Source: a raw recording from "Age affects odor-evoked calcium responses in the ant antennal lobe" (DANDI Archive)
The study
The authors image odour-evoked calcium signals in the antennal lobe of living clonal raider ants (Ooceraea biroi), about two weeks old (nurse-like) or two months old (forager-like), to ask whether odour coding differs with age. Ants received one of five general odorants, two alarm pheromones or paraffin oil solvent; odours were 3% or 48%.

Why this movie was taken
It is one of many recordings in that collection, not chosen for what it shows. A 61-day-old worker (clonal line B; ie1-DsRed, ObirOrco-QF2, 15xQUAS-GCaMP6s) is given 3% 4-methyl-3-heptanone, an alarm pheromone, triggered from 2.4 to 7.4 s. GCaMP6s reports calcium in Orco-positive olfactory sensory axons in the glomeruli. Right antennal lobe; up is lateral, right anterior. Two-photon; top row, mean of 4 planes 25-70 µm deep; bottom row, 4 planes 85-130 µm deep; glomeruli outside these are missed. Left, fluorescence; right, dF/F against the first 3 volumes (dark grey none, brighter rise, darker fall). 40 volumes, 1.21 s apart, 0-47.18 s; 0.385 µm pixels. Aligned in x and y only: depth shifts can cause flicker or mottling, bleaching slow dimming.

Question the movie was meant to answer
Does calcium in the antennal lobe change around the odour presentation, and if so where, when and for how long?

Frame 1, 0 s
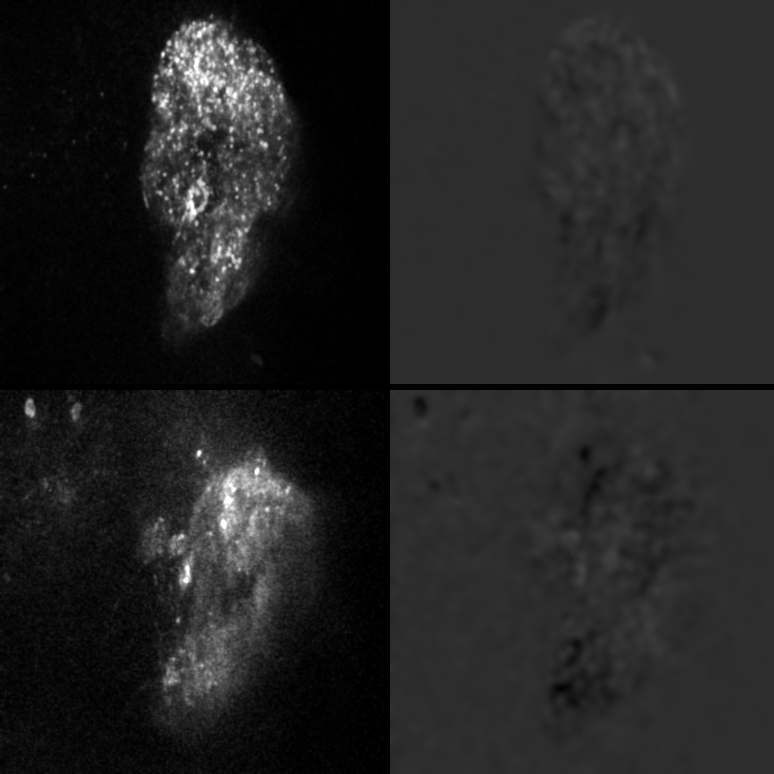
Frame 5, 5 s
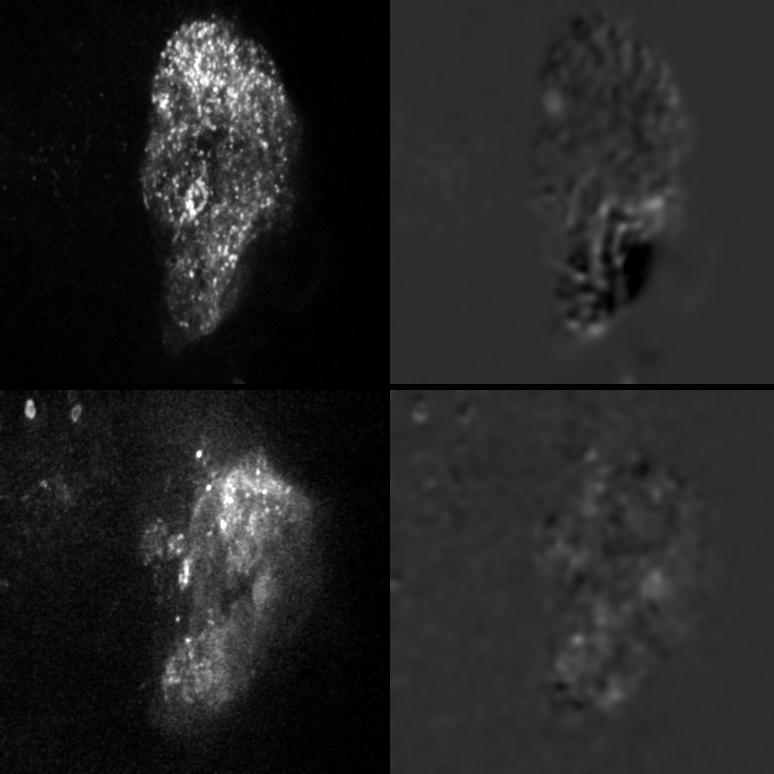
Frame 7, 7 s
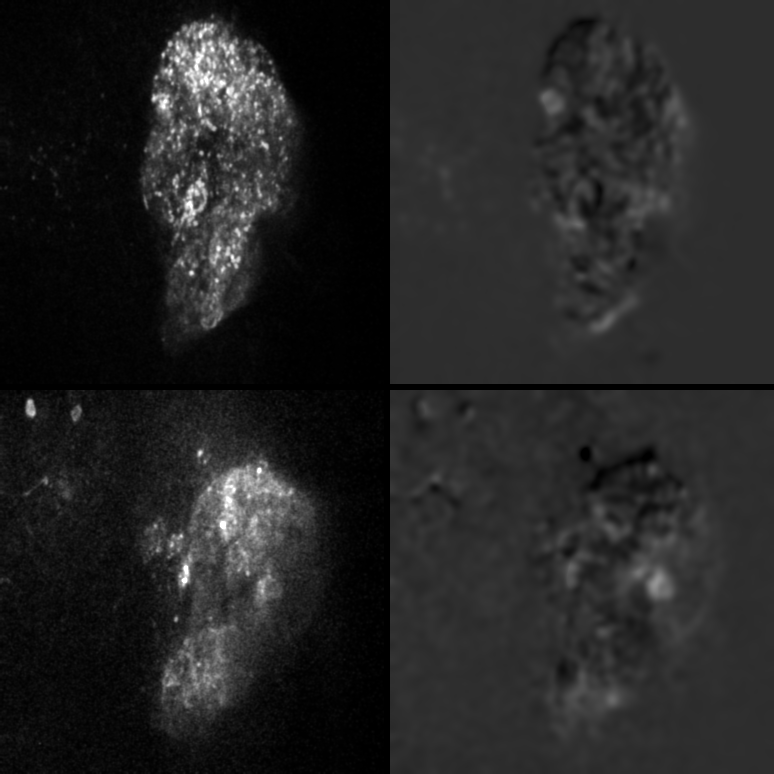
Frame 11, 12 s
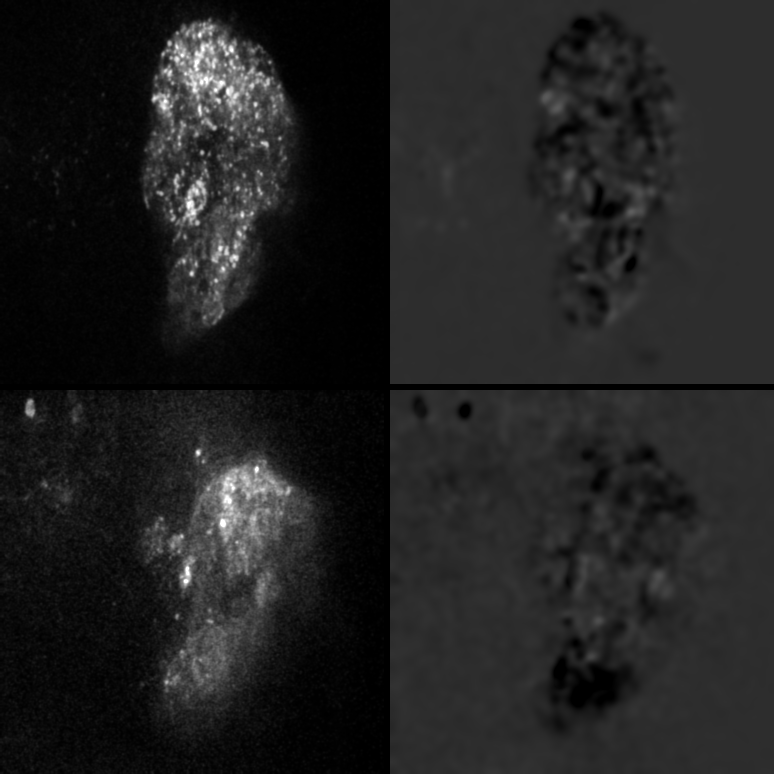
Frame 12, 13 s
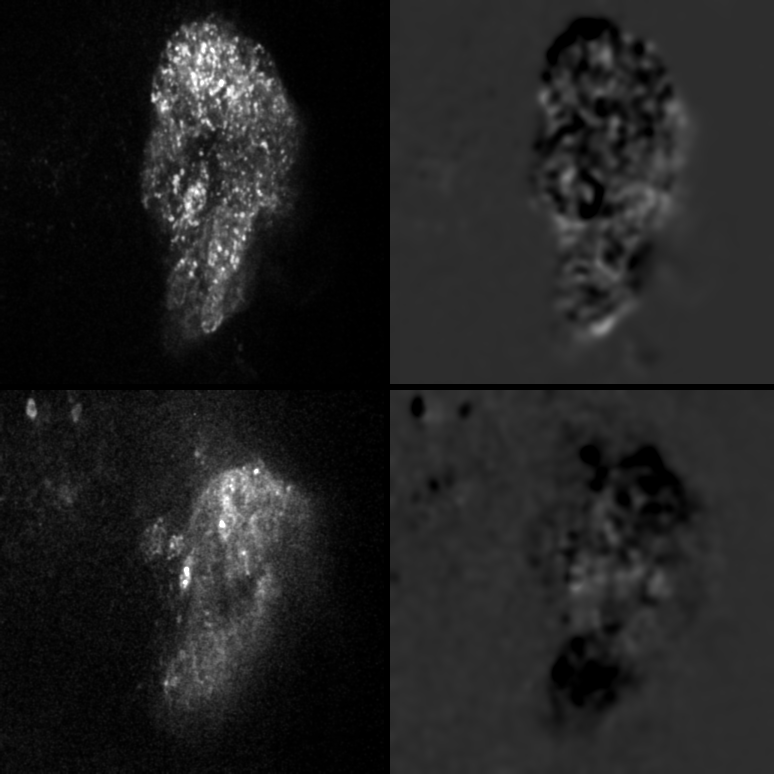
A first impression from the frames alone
Two glomerulus-sized places gain calcium signal during the pheromone pulse and hold it for several seconds afterwards. Seen: two compact round spots brighten by about 5 s, strengthen by 7 s to about 25% (superficial) and 45% (deep), and hold to about 11 s in fixed places while neighbouring tissue shifts. Established: Orco axons sharing a receptor converge on one glomerulus, and GCaMP6s in them reports input. Inference: sparse pheromone input. According to the summary, the repeat recording shows both places again, but isopropanol also brightens the deep one. The deep place may therefore be broadly tuned and the superficial one more selective.

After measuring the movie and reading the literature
Alarm scent brightens two spots in ant brain
When one older raider ant is given an alarm pheromone, two tiny spots in its smell centre brighten for about 15-20 seconds after the puff in both trials opened, but the same spots also brighten more weakly with isopropanol, so they are not shown to be pheromone-specific.

In one older worker, low-dose alarm ketone is followed by brightening in two compact places, in 2 of 2 trials: the posterolateral edge of the superficial lobe and the anterior side of the deep lobe. In the main movie they average +24% and +36% over 4.8-11 s, with 2 of 151 and 0 of 186 control discs as high. The superficial spot would not stand out alone; the edge at (106,284) is brighter. In the repeat they average +44% (three in-focus volumes only) and +24% by the same registered measure. Asked which places are high in both trials at once, each depth returns the reported spot first.

Several tests count against a stronger claim. No solvent or blank trial was among the movies. Depth could not be registered, because each row averages four planes, so projection plus motion could have made or diluted a spot. Removing four motion components leaves three of four steps intact, but the main deep step falls to 0.04. The deep spot in the repeat already rises at frame 3, and the superficial spots keep an excess at 36-47 s, so drift contributes. No clear match appeared in three other ants, with crude alignment.

The tuning reading does not hold. Isopropanol brightens both places: the superficial one by 9-16%, the deep one by 23%, equal to the repeat's pheromone value, and the peak common to all three trials lies at both spots. The superficial place prefers the pheromone in amplitude, but one isopropanol trial cannot show selectivity, and a general response to the valve or solvent remains possible. The paper's Methods say each ant was flat to paraffin oil first.

The brightening also outlasts the 11 s stated: it is still present at 17-19 s in the main movie and to about 23 s in the repeat, with dips when the lobe shifts. Lingering odour, prolonged firing and drift are untested.

The nearest paper is the source (PMC11265976, opened). It reports sparse alarm-pheromone responses and a median of two responding regions in old ants for this ketone at 48%; captions indicate maps and time courses. Camponotus projection neurons also return slowly after odour (PMC2841603). What is left is detail from one ant at 3%.

Verdict: the two spots are real and repeat in this ant. Odour-evoked input to two glomeruli is the best reading, at about 75%; pheromone selectivity is unsupported.

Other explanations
(1) A response common to any trigger (air switch, pressure, solvent), about 12%. For: both places also rise with isopropanol; no solvent trial. Against: superficial is 2-5 times larger with pheromone; Methods say each ant had a constant baseline on paraffin oil first. Two odours sharing receptors would give the same picture.
(2) Depth motion, about 12%. For: only x-y alignment; equal blobs elsewhere in main superficial; main deep step absorbed by motion components; deep frame 3 rise in the repeat; a brain moving the same way each time could favour the same places. Against: other three steps survive; focus score similar early and late in main.
(3) Coincident spontaneous activity, about 1%.
Long tail: lingering odour, prolonged firing and slow drift are untested. GCaMP6s decay of seconds (established knowledge) looks too short alone.

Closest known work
PMC11265976 (opened) is nearest: same data set, odour and age; same sparse response, median 2 ROIs in old ants. Differs: captions show 48% and group data, and the text does not discuss a tail for this odour. Left as new: only single-ant detail at 3%.
PMC2841603 (opened): Camponotus fellah projection neurons; return to baseline over several seconds, sometimes a prolonged tonic component; differs in species, cell type, odours, 1 s stimulus.
Hart et al. Cell 2023 (ref. 18): tried as PMC10334690, an id recalled from memory, not in the collection.
PMC1635514 (pheromone-sensitive ant glomeruli, cited in PMC2841603): not in the collection.
PMC13733831 (opened, abstract length only, no match): spontaneous activity in developing ant OSNs; lead only.

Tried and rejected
Annulus-normalised maps included off-lobe cells (infinities) and a misplaced superficial ROI at (108,164), z 1.2; re-centred on the repeat's peak. That annulus-map correlation between repeats was only 0.10 superficially early and -0.24 at 12-24 s: similarity rests on two sites, not on the map. A brute-force registration gave no output; replaced by FFT. Other ants: superficial percentiles 76, 0, 65; deep 73, 48, 92; the deep 92 is the ethanol ant; weak negatives because lobes were matched by bounding box. Projection: each row is the mean of 4 planes 15 um apart, so neighbouring glomeruli can mix and z-shifts can mimic or dilute a rise; averaging could have produced a spot in one trial and, if brain motion is stereotyped, in more.

